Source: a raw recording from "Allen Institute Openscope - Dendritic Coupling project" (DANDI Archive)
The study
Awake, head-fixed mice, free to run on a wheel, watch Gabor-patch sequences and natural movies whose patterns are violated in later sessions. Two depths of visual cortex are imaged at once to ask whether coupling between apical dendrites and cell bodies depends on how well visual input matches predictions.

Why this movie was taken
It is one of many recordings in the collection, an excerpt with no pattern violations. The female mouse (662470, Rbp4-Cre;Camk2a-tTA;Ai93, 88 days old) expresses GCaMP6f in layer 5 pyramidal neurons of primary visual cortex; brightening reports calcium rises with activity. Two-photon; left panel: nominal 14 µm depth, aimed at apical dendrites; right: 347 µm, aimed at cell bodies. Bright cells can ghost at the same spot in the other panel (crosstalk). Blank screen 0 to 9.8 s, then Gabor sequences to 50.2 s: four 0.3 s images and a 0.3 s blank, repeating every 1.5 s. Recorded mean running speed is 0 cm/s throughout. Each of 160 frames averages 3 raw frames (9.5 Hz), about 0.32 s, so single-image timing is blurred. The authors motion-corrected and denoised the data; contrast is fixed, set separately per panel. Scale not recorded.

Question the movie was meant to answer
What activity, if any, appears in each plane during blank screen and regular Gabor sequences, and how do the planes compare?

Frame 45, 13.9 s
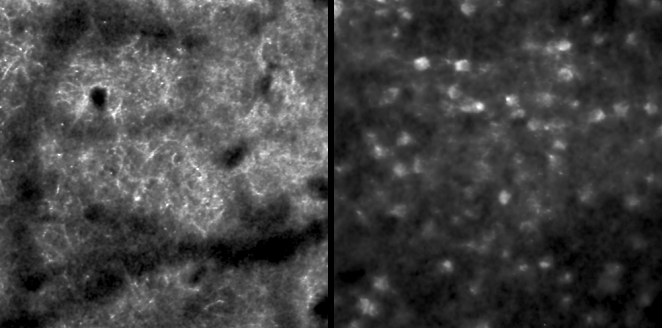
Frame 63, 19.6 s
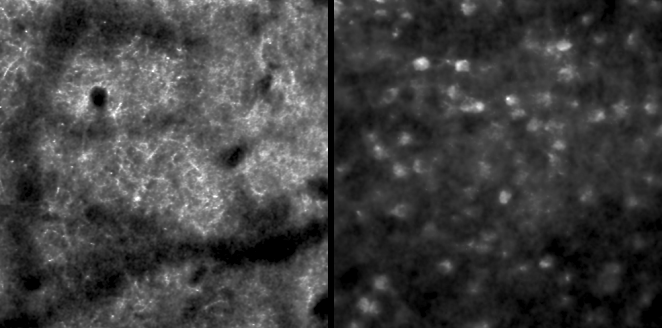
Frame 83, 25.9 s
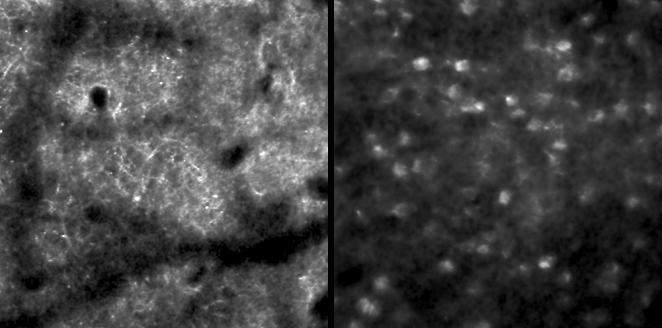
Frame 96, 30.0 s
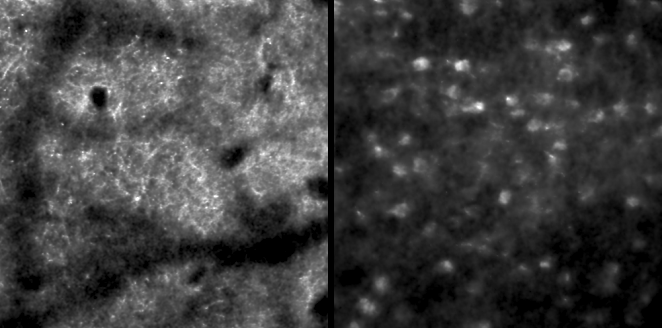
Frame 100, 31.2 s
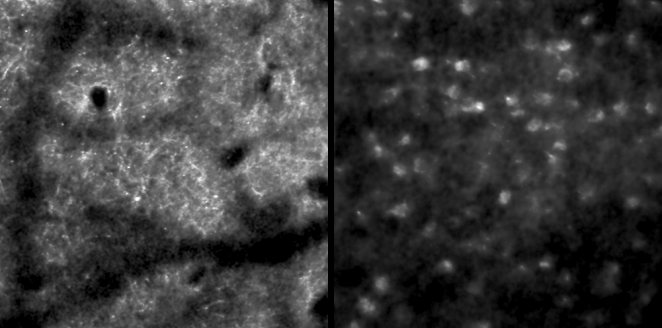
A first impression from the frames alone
One soma bursts with either a nearly silent or a broadly active tuft pattern. Seen: separate central tuft segments light up with the lower-edge soma at 43.6 s and again, in much the same pattern, at 48.0 to 48.3 s. Both sites fade within about a second. At 10.1 to 10.4 s the same soma burst with only one of these segments lit. The tuft sites do not overlie the soma, so crosstalk is unlikely. Inference: if they belong to one cell, the tuft may be recruited in a graded or switch-like way, by dendritic spikes or variable back-propagation, and more readily late in the movie. Shared input to different cells remains possible.

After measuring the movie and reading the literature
Same-size cell-body bursts, with or without dendrites
One mouse visual-cortex neuron gave three similarly strong cell-body calcium bursts; a branching pattern near the brain surface that is probably its own dendritic tree lit up broadly in two of them, but in the third only one short stretch lit, and a week later one of four bursts in the apparent same cell again came without visible dendritic signal.

Layer 5 neurons send a trunk to the brain surface, where it branches into a tuft. Whether a cell-body burst reaches that tuft is what this dataset was collected to ask.

The observation holds. One soma near the lower edge bursts three times. In two of three bursts, at 43.6 and 48.0 s, a branched pattern lights in the upper plane; the two masks share 528 pixels and the event maps correlate 0.68. At 10.1 s one stretch brightens (98 units against 210 and 130 later), while the remaining 575 pixels change by 6 units or less, against 136 and 107. The first burst was not smaller: its unclipped flank reads 110, against 107 and 107. Drift and crosstalk do not explain the difference. Averaging three raw frames hides sub-frame order but treats all bursts alike; denoising was not tested against raw data.

Ownership is inferred, since no trunk can be traced. Soma and tuft correlate 0.85 at zero lag against 0.34 shifted, and no other deep cell clearly fits both events. On day 95, registration found the soma within a pixel. The day-88 tuft template matched three of four bursts (0.51-0.54; best elsewhere 0.36; mirrored at most 0.29) and not the fourth (0.02). In the smallest matching burst this soma was the strongest riser in the deep plane, which weakens the shared-input rival.

Several measurements pull the other way. In the two strong day-95 events many cells fired together, and the tuft area was lit at frame 52 before the soma had fully risen. Those bursts were also larger (flank sums 559 and 791) than the silent one (259), although the silent one exceeded the third (138), whose mask rise equals its null maximum. The lit stretch of 10.1 s also rose alone at 6.3 s, so it may be another cell's dendrite. A diffuse rise at frames 130-131 gave a template score of 0.44 with the soma quiet.

The best reading is variable tuft recruitment in one apparent neuron, about 70%: 5 of 7 bursts with the pattern, 2 of 7 without. Size alone does not explain it on day 88. Mechanism is untested: equal calcium need not mean equal spike rate, and inhibition or missing layer 1 input would look the same. Graded or switch-like recruitment, and 'more readily late', cannot be judged.

No publication from this dataset was found. The kind is known: Francioni and colleagues report 39% of V1 layer 5 somatic events undetected in the tuft, some relatively large, and rare branch-specific events. What remains is the size-matched contrast in one pair, with a silent burst again a week later. The full sessions, about 37,000 raw frames each, and a trunk trace would settle it.

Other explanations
1. Two neurons sharing input, about 15%. For: no traced trunk; dense labelling; population events on day 95; frame 52 tuft-area lead. Against: unique partner on day 88; frames 2-4 of day 95, where this soma dominates.
2. A second overlapping soma made the 10.1 s burst, about 8%. For: unclipped profiles correlate 0.88-0.93 with later events, below 0.97-0.98 within an event. Against: the two later events differ from each other as much (0.88-0.93); centroids agree within about 0.7 px.
3. Smaller burst with tuft signal under detection, under 5% on day 88. On day 95 size partly tracks tuft strength across the larger bursts, but the 138-unit burst with pattern against the 259-unit burst without runs the other way. Equal calcium does not prove equal spike rate.
4. Depth shift, motion, denoising, averaging or crosstalk, under 3%. Structure was stable at both silent bursts and there was no ghost signal. Averaging three raw frames hides order within 0.32 s but would treat all bursts alike; denoising was not tested on raw data.
5. The lit stretch at 10.1 s is a crossing dendrite of another cell, about 30%. For: it lit alone at 6.3 s without the soma. This would leave a burst with a silent tuft and remove only the branch-local part.

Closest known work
Nearest opened: PMC6974354 (Francioni 2019; passages), V1 layer 5, awake mice. Same: mostly tuft-wide events matched by the soma; 39% of somatic events not detected in the tuft; relatively large somatic and trunk events lacking distal signal, with active inhibition suggested; branch-specific events under 3%, mostly smallest. Differs: compartments 170 um apart imaged in pairs with GCaMP6s; attenuation mainly amplitude-dependent. Left as new, in the passages read: size-matched bursts in one soma-tuft pair giving broad tuft against a single stretch, with a silent burst again a week later.
Beaulieu-Laroche 2019 (not opened; described): 73.4% of somatic events paired with dendritic ones.
PMC10860604 (opened, passages): cites context-dependent coupling; different neurons per compartment.
PMC10192216 (opened, passages): separate planes.
PMC13537764 (opened, passages): frontal layer 5, soma and tuft mostly in alternating sessions; cites Otor 2022 (not opened) for early-bifurcating tufts with independent hemi-trees.
PMC11677229, PMC7001879 (not opened): tuft-wide spikes in barrel cortex.

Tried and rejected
Clipping hiding a small first burst: rejected. Plane drift and repeated frames: rejected. Crosstalk: rejected. Another deep cell owning the tuft on day 88: none clearly found, including day-95 partner cells mapped back. Template matching anywhere by chance on day 95: rejected by displaced and mirrored templates. Same cell on day 85: deep-plane match only 0.27-0.33, not used. Strict 'only one segment': softened. Graded against all-or-none: seven bursts are too few. Screen across movies: confounded by population co-activity, not used as proof.

